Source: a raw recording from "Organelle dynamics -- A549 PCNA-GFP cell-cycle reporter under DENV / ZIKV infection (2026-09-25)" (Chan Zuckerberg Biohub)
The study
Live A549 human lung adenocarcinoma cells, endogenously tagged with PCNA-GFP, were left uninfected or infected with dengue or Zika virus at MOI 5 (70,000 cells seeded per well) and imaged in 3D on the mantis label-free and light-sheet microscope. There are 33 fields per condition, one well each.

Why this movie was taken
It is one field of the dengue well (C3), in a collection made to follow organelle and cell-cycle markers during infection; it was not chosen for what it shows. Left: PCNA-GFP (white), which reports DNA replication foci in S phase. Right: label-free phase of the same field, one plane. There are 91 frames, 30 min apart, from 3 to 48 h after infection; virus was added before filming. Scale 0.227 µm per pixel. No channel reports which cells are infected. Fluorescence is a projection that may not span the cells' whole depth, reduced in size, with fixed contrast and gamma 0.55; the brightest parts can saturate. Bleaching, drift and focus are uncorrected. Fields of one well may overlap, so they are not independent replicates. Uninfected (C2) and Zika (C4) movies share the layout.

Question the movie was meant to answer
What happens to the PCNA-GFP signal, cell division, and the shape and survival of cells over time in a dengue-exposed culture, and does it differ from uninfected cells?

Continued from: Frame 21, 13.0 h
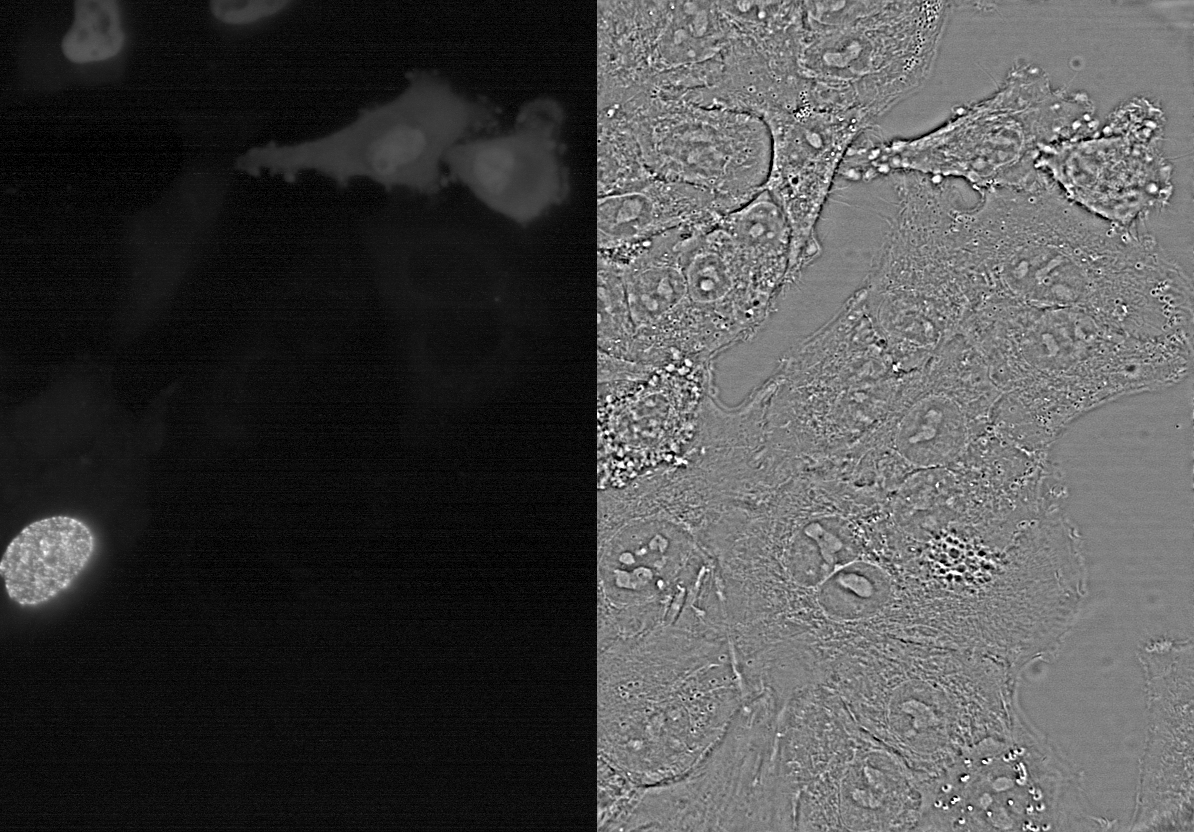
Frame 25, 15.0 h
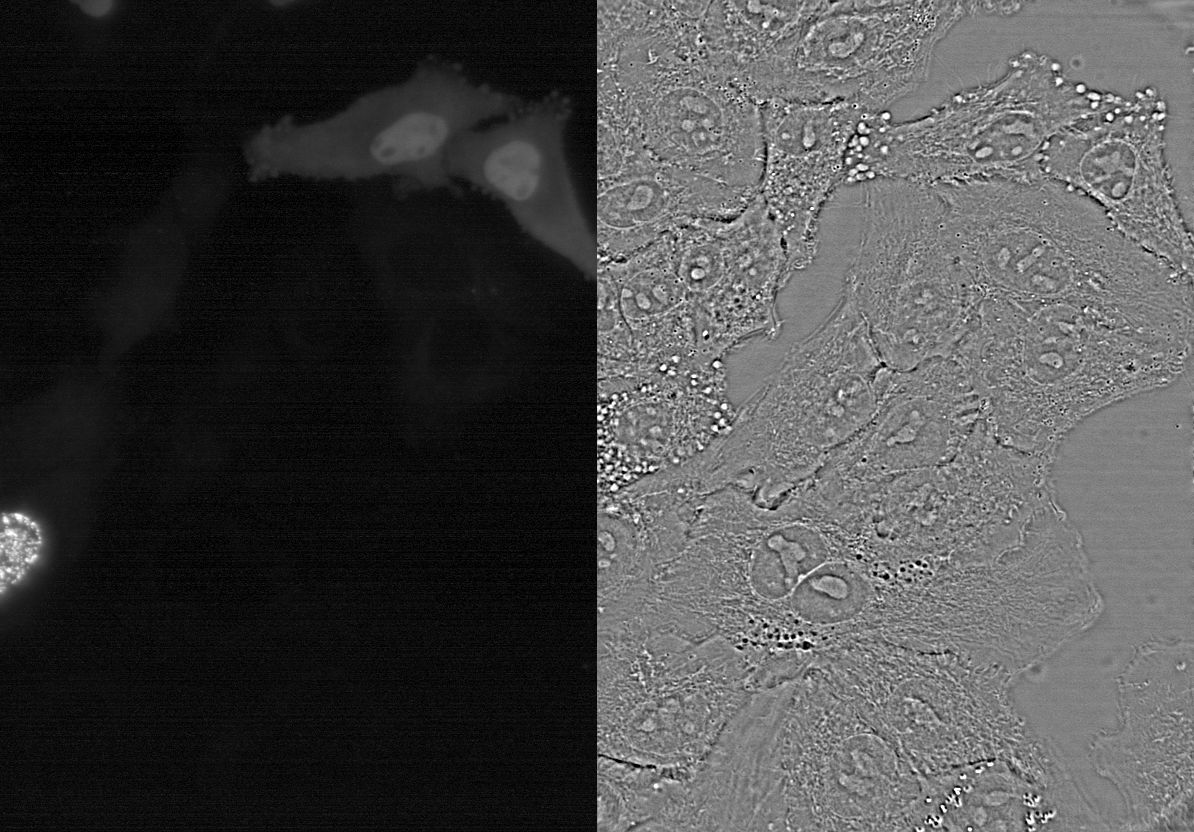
The branched cell's daughters complete their mitotic exit and settle into G1. PCNA becomes steadily more concentrated in both nuclei, and by 15.0 h it is smooth around dark gaps matching nucleoli seen in phase. This fits restored nuclear import and rebuilt nucleoli, without replication clamps. Both daughters flatten, and one extends a long process away from its sister, though cytoplasmic PCNA and edge blebs persist.

The lower-left nucleus advances into mid-to-late S: its mottled foci sharpen into coarser spots and its rim breaks into bright patches, as expected when compact and lamina-associated chromatin replicates. It has now replicated for at least 11 h. Slow S phase is possible, but one cell cannot tie that to dengue.

The left-edge cell flattens and shows a nucleus, further favouring mitotic exit. In the paired-nuclei cell, granules thin on one side while another cluster appears across the nuclei by 14.5 h, probably through transport or focus. Their contrast is opposite to dense nucleoli, so fluid-filled vesicles now seem at least as likely as lipid droplets. No death is evident.

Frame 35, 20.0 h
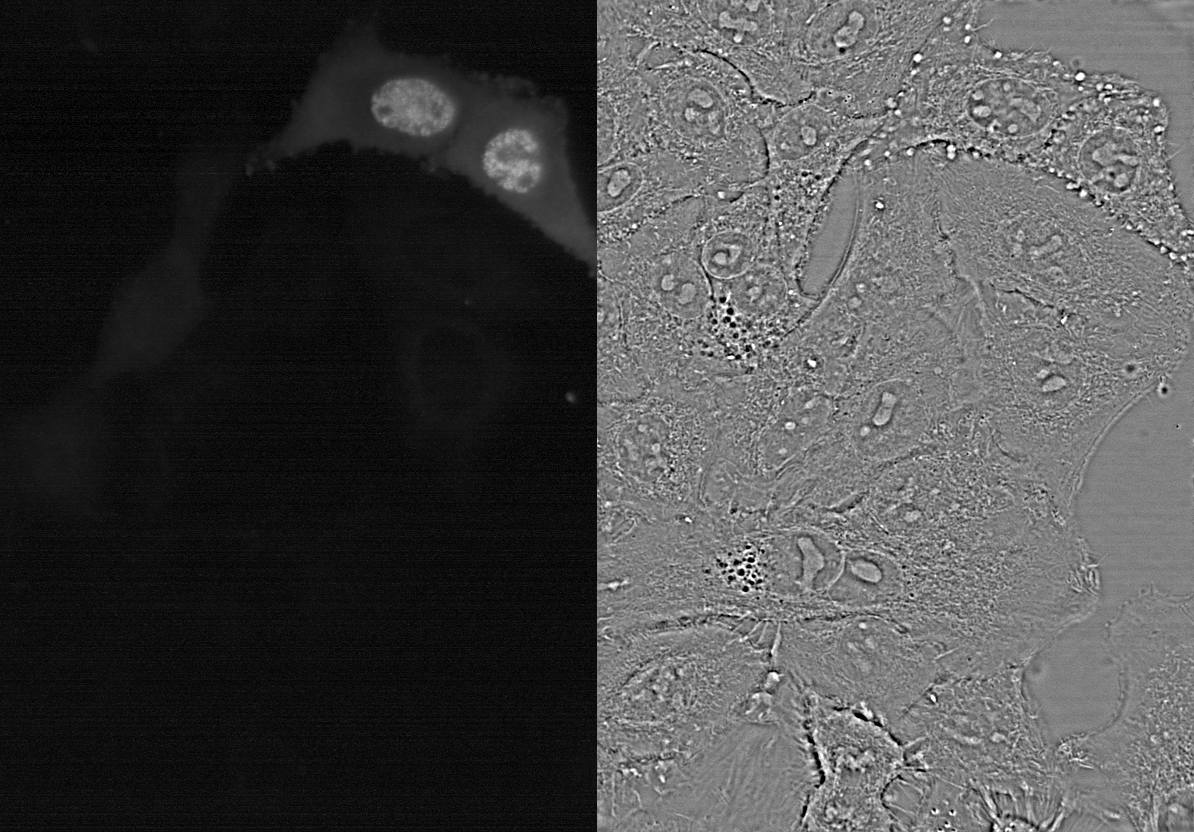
Both branched-cell daughters enter S phase, so cells born after exposure can start a new round of replication. The daughter nearer the left cluster shows its first foci at 16.0 to 16.5 h and its sister by 18.0 h. By 20.0 h both nuclei hold many fine PCNA foci that spare the nucleoli, as expected when clamps load at early-firing origins. G1 therefore lasted roughly 4 and 5.5 h; such spread between sisters is common in other cells and needs no viral explanation.

The lower-left nucleus gathers its PCNA into large late-S clusters at 15.5 h and turns smooth by 16.0 h, consistent with G2. Its foci had first appeared at about 3.5 to 4.0 h, so its S phase lasted about 12 h: slow, but not permanently stalled. It then leaves the field.

Near the lower edge, one cell loses its clear nucleus at 15.5 h, contracts at 16.0 h and is flat again by 16.5 h, and another constricts into two joined bodies by 20.0 h; both are probably dividing, though no PCNA confirms it. Spreading cells narrow the gap beside the left cluster, where one cell accumulates vesicles from about 16.0 h, possibly through stress or altered endocytosis. No death is evident.

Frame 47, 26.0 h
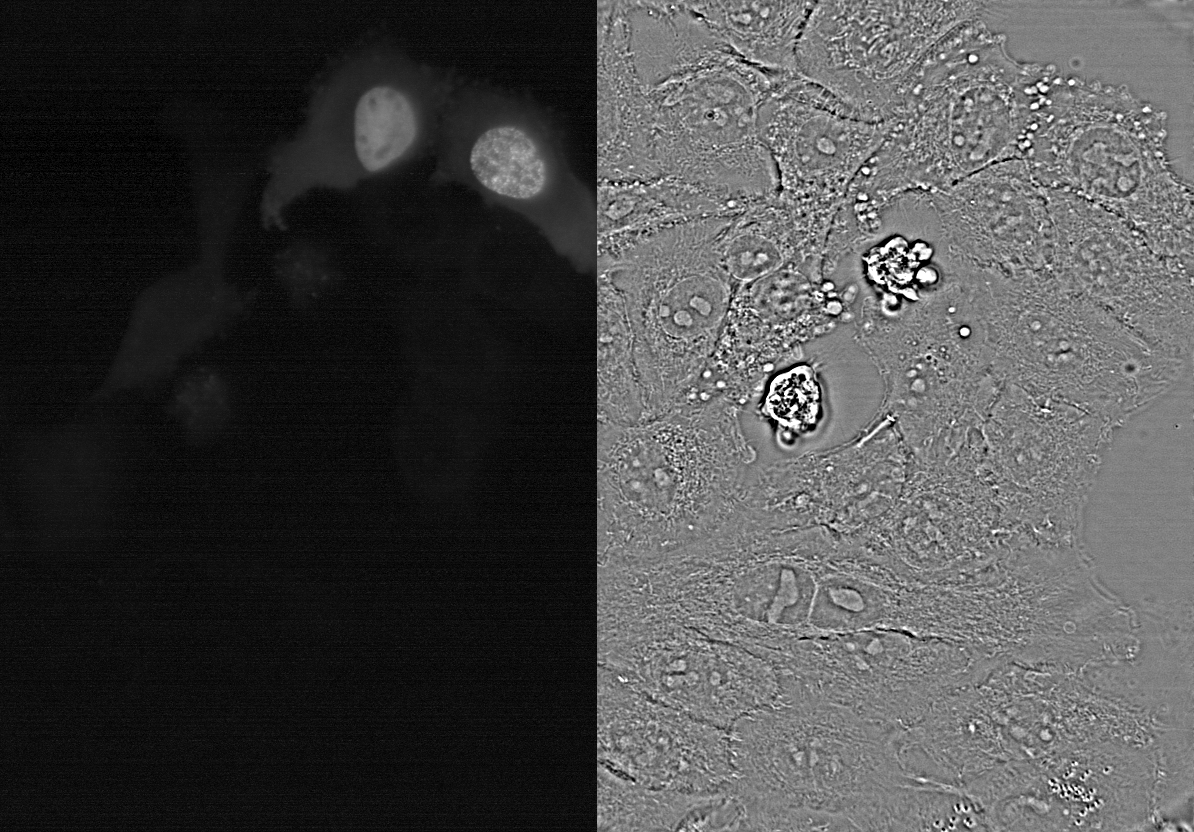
The first cells die, while others keep dividing. At 23.5 h a cell beside the left cluster breaks into a mass of blebs and rounds up by 24.0 h, and at 24.5 h another does the same nearby, each leaving bare substrate. Such blebbing and shrinkage fit apoptosis, though no death marker confirms it. The timing suits dengue replication, but bystander or imaging stress could also kill. The vesicle-rich cluster cell appears to survive.

Divisions continue: a lower-left cell forms two daughters by 21.0 h, and one beneath the tagged sisters does so by 22.0 h. A third contracts at 24.0 h and two profiles follow by 24.5 h; its faint signal lay outside the nucleus beforehand, so the shape, not PCNA, suggests division. A central cell contracts at 23.0 h, but its outcome is unclear.

The tagged sister nearer the cluster loses its foci by 21.5 h, after only about 5 h of replication. They vanish straight from a fine pattern, without the bright rim and coarse foci its mother showed for three hours, and its nucleus is about a fifth smaller than hers in G2. It may have completed S phase unusually, or unloaded its clamps with DNA unfinished. Its smooth state has lasted 4.5 h, longer than its mother's G2. Its sister retains many foci and is still replicating.

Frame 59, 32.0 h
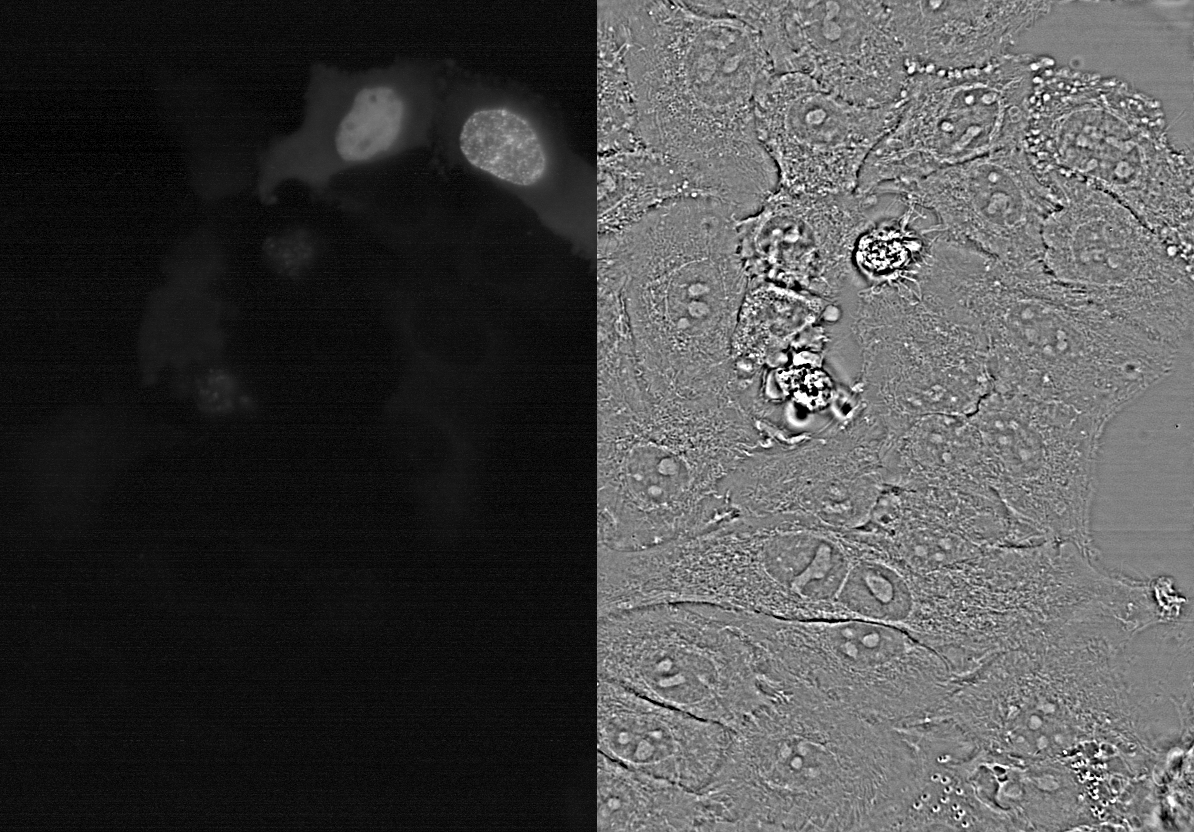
The two tagged sisters both slow down, at different cell-cycle steps. The one nearer the cluster keeps smooth PCNA in a single, undivided nucleus that does not grow, and this state now exceeds 10 h, against about 1 to 2 h for its mother's G2. A checkpoint arrest after damage, incomplete replication or infection could hold it, but smooth PCNA alone cannot separate G2 from an arrested or G1-like state. Its sister has replicated for about 14 h: its nucleus enlarges, and its PCNA passes from patches at 28.0 to 30.0 h to bright foci and a rim by 32.0 h, so S phase is slow but advancing. Light stress could contribute to both.

Other cells still divide. The vesicle-rich cluster cell rounds by 31.0 h, and two granular bodies follow by 31.5 h, probably daughters, so heavy vesiculation did not block mitotic entry. Its faint signal was already diffuse and adds no cycle information. A central cell contracts with a plate-like band inside at 27.0 to 27.5 h and respreads by 28.0 h, probably another division.

The two dead cells remain as shrunken, punctate remnants, while living neighbours spread into the bare substrate beside them. A rounded body at the field's lower-right corner from 27.0 h turns blistered by 31.5 h, possibly another dying cell.

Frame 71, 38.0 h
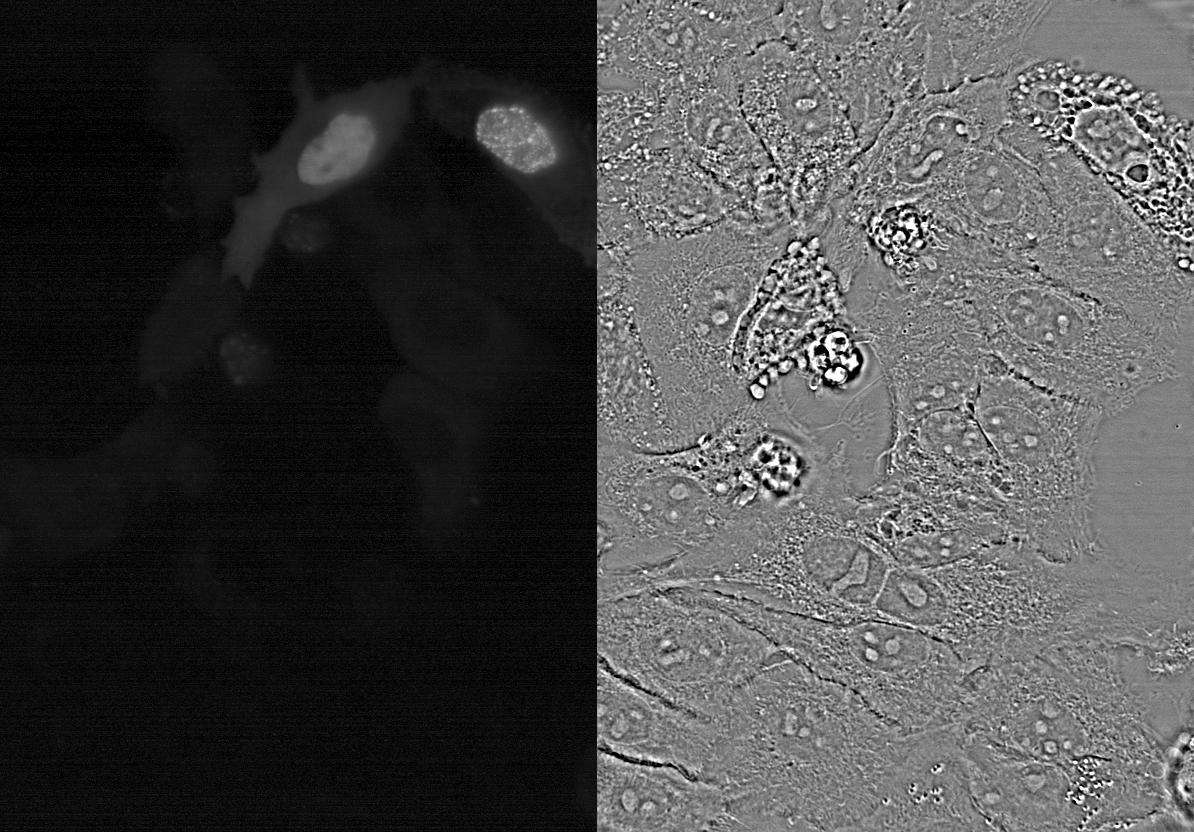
The sister still replicating its DNA is now becoming severely stressed. Vesicles already lined its edge at 32.0 h. Larger ones appear beside the nucleus by 36.0 h, and from 36.5 h they fill the cytoplasm and crowd around a nucleus that has lost almost a quarter of its area since 32.0 h, probably through disturbed endosomal, lysosomal or ER membrane traffic. Dengue remodels ER, but light stress or failing metabolism could also do this. Its PCNA resolves into bright foci, several along the rim, fitting late S after about 20 h of replication. It has neither finished nor visibly died.

The other sister keeps smooth nuclear PCNA, now for more than 16 h. It sends a long process past the dead remnants, remaining motile and attached despite not dividing.

A third cell collapses between 35.0 and 35.5 h into a blebbed body, baring substrate, consistent with apoptosis. Upper-left cells round at 33.0 and 36.0 h and flatten again, probably dividing. Of the two granular bodies, one flattens while the other stays packed with vesicles, so respreading is unequal.

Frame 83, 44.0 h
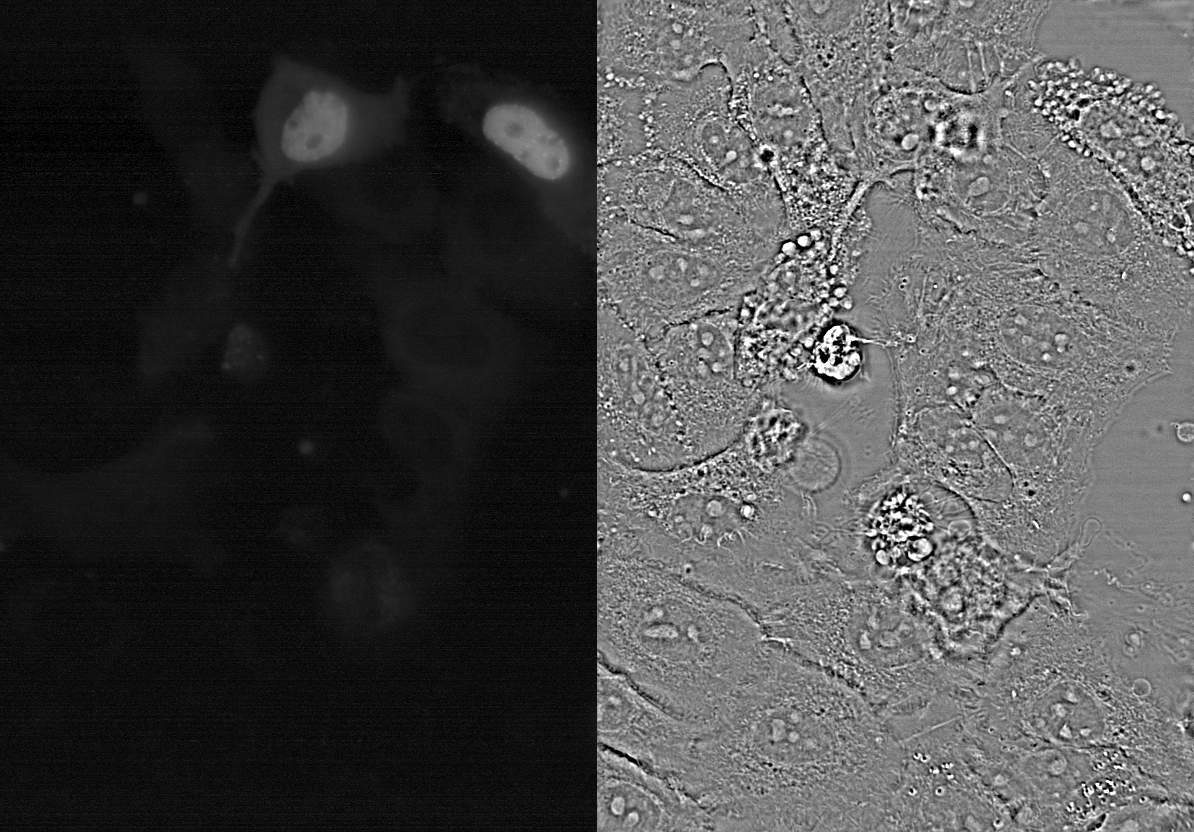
The slow-replicating sister probably leaves S phase at last. Its PCNA foci disperse at 40.0 h, while the neighbouring tagged nucleus stays equally sharp, and return by 41.0 h, so its clamps may briefly have unloaded. They give way by 42.5 h to a smooth signal sparing the nucleoli, which persists at 44.0 h. This fits clamp unloading after about 24 h of replication, though aborted synthesis is possible. Vesicles retreat from around its nucleus but still crowd the edge, so its membrane stress eases without disappearing. The other sister stays smooth and undivided for more than 22 h, and its process thins as the cell body compacts. A dead remnant ends up against it, perhaps dragged or engulfed.

The paired-nuclei cell contracts onto retraction fibres at 40.5 h, within one frame interval, and remains a blebbing, granular body. Its dim signal surrounded dark nuclei beforehand, so the two dim lobes now seen do not show two PCNA-filled daughter nuclei. Failed mitosis or collapse both fit. By 42.5 h a separate blebbed body stands beside it, where a granular neighbour lay, probably another apoptosis-like death. A left-cluster cell contracts at 40.5 h and forms two joined daughters by 41.0 h. The dead cell from 35.5 h bears a clear blister, as in secondary necrosis.

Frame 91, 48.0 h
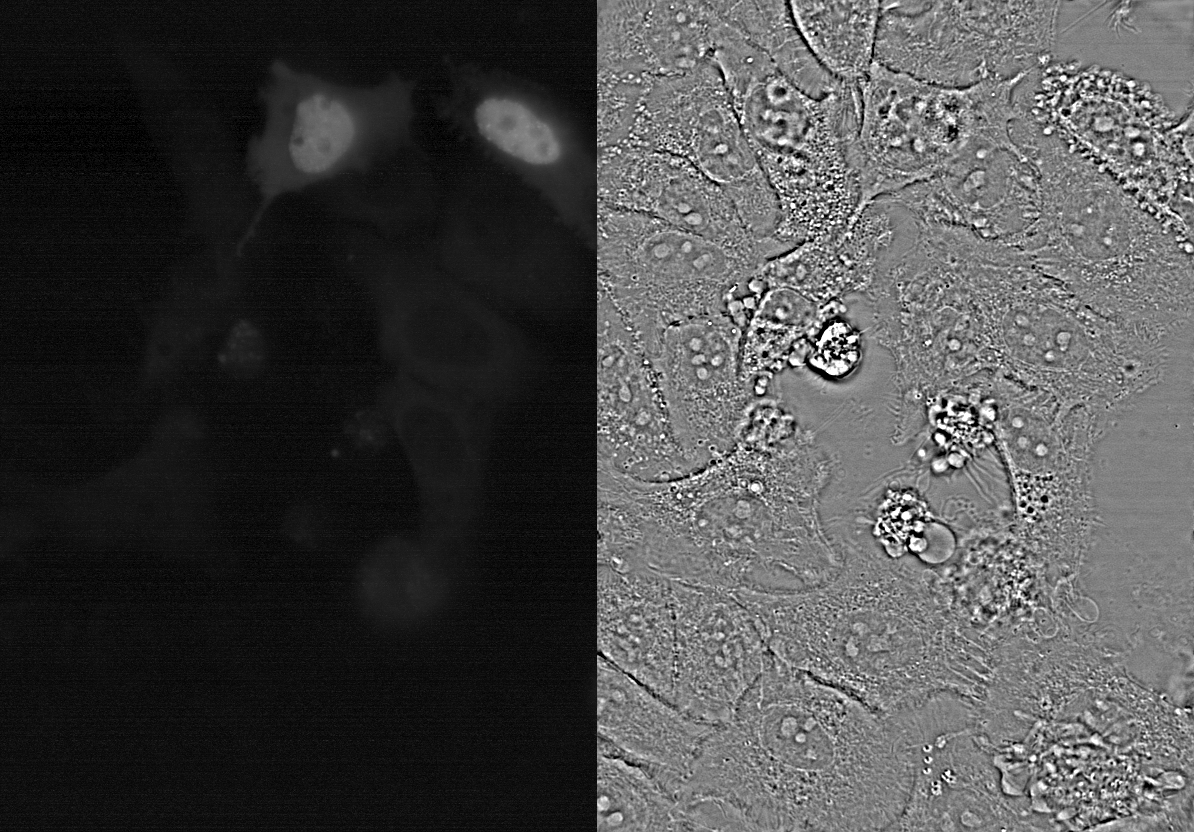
Death and division continue side by side to the end of the movie. A central cell collapses between 45.0 and 45.5 h into a blebbed body on retraction fibres, baring substrate and later showing faint fluorescent specks, again consistent with apoptosis. The paired-nuclei cell's granular body stops spreading and compacts, its dim lobes merging into one diffuse glow without a nucleus, which favours failed mitosis or collapse over normal division. A lower-right cell contracts into a ragged, blebbing shape by 47.5 h; its outcome is unknown. In contrast, a lower-left cell rounds smoothly at 46.5 h, and two flat neighbours occupy its place by 48.0 h, probably daughters.

Both tagged sisters survive undivided with smooth PCNA. The first has been smooth for about 26 h; the slow replicator has stayed smooth for about 5.5 h, supporting S-phase exit, though vesicles still line its edge.

Late stress and death thus affect some cells while others cycle. Without an infection marker, this field alone cannot attribute that to dengue.

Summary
PCNA clamps gather at replication sites in S phase, disperse in G1 and G2, and spread through the cell when the nuclear envelope breaks down. Early on, A549 cells used this cycle normally. The upper-edge cell left S phase by 6.0 h and divided by 8.0 h. The branched cell replicated until about 9.5 h, entered mitosis by 11.5 h and produced two daughters by 12.5 h. Both daughters began replicating between 16.0 and 18.0 h, then departed from their mother's course. One lost its foci by 21.5 h, without a late-S pattern, and stayed undivided with smooth PCNA to 48.0 h. Its sister kept foci for about 24 h, filled with vesicles by 36.5 h, and turned smooth by 42.5 h.

Apoptosis-like collapses appeared at about 23.5, 24.5, 35.5, 42.5 and 45.5 h. Meanwhile, faintly tagged or untagged neighbours kept rounding and respreading, probably dividing, as late as 46.5 to 48.0 h. Most visible cells stayed attached, and some spread into space left by the dead.

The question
Replication, G2 and mitosis proceed early (3.0, 8.5 and 13.0 h). Later, the two tagged sisters that can be followed show prolonged S phase or a prolonged smooth state, while blebbed bodies accumulate nearby. Many cells remain flat with intact nuclei, so there is no general collapse. Only a few related cells carry enough tag to stage, and most divisions are inferred from shape.

Death is the clearer difference from uninfected cells. Frames sampled from three C2 fields between 20 and 48 h show one clear collapse in an increasingly crowded layer, against about five here; two other fields of the dengue well each gather at least five dead bodies. With one well per condition and no infection marker, this association is not proof that dengue killed them. The cell-cycle difference is weaker: one uninfected tagged nucleus stayed smooth and undivided for all 45 h, and another held foci for at least 12 h. Only the 24 h S phase exceeds what these controls showed.

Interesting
1. One daughter lost its foci after about 5 h, skipping the rim and coarse foci its mother showed for three hours. In HeLa cells late S takes about 4 h, and mild replication stress that activates Chk1 suppresses mid and late foci [PMC3447815], so replication may have been left unfinished. Smooth PCNA for 26 h could then be checkpoint arrest, G2, or mitosis skipped into a G1-like state. The missing late pattern is clear; the cause is uncertain, since long smooth states also occur without virus. EdU, DNA content, cyclin B1, p21 and γH2AX would distinguish these.

2. The slow-replicating sister's vesicles peaked near 38.0 h and then partly retreated, and a vesicle-rich cluster cell still entered probable mitosis by 31.0 h. Vesiculation may be reversible stress rather than commitment to death. Confidence is moderate; uninfected cells also hold vesicle clusters. Dextran uptake, LAMP1, an ER marker and dengue NS3 staining could identify the compartment and link it to infection.

3. The closely paired nuclei, probably in one binucleate cell, stayed together for about 37 h before contraction at 40.5 h ended in a compact body. Extra centrosomes may have caused failed mitosis; a giant uninfected cell also contracted into a granular, blebbed mass but yielded several tagged nuclei. Confidence is low. Membrane, histone and centrin labels would test this.

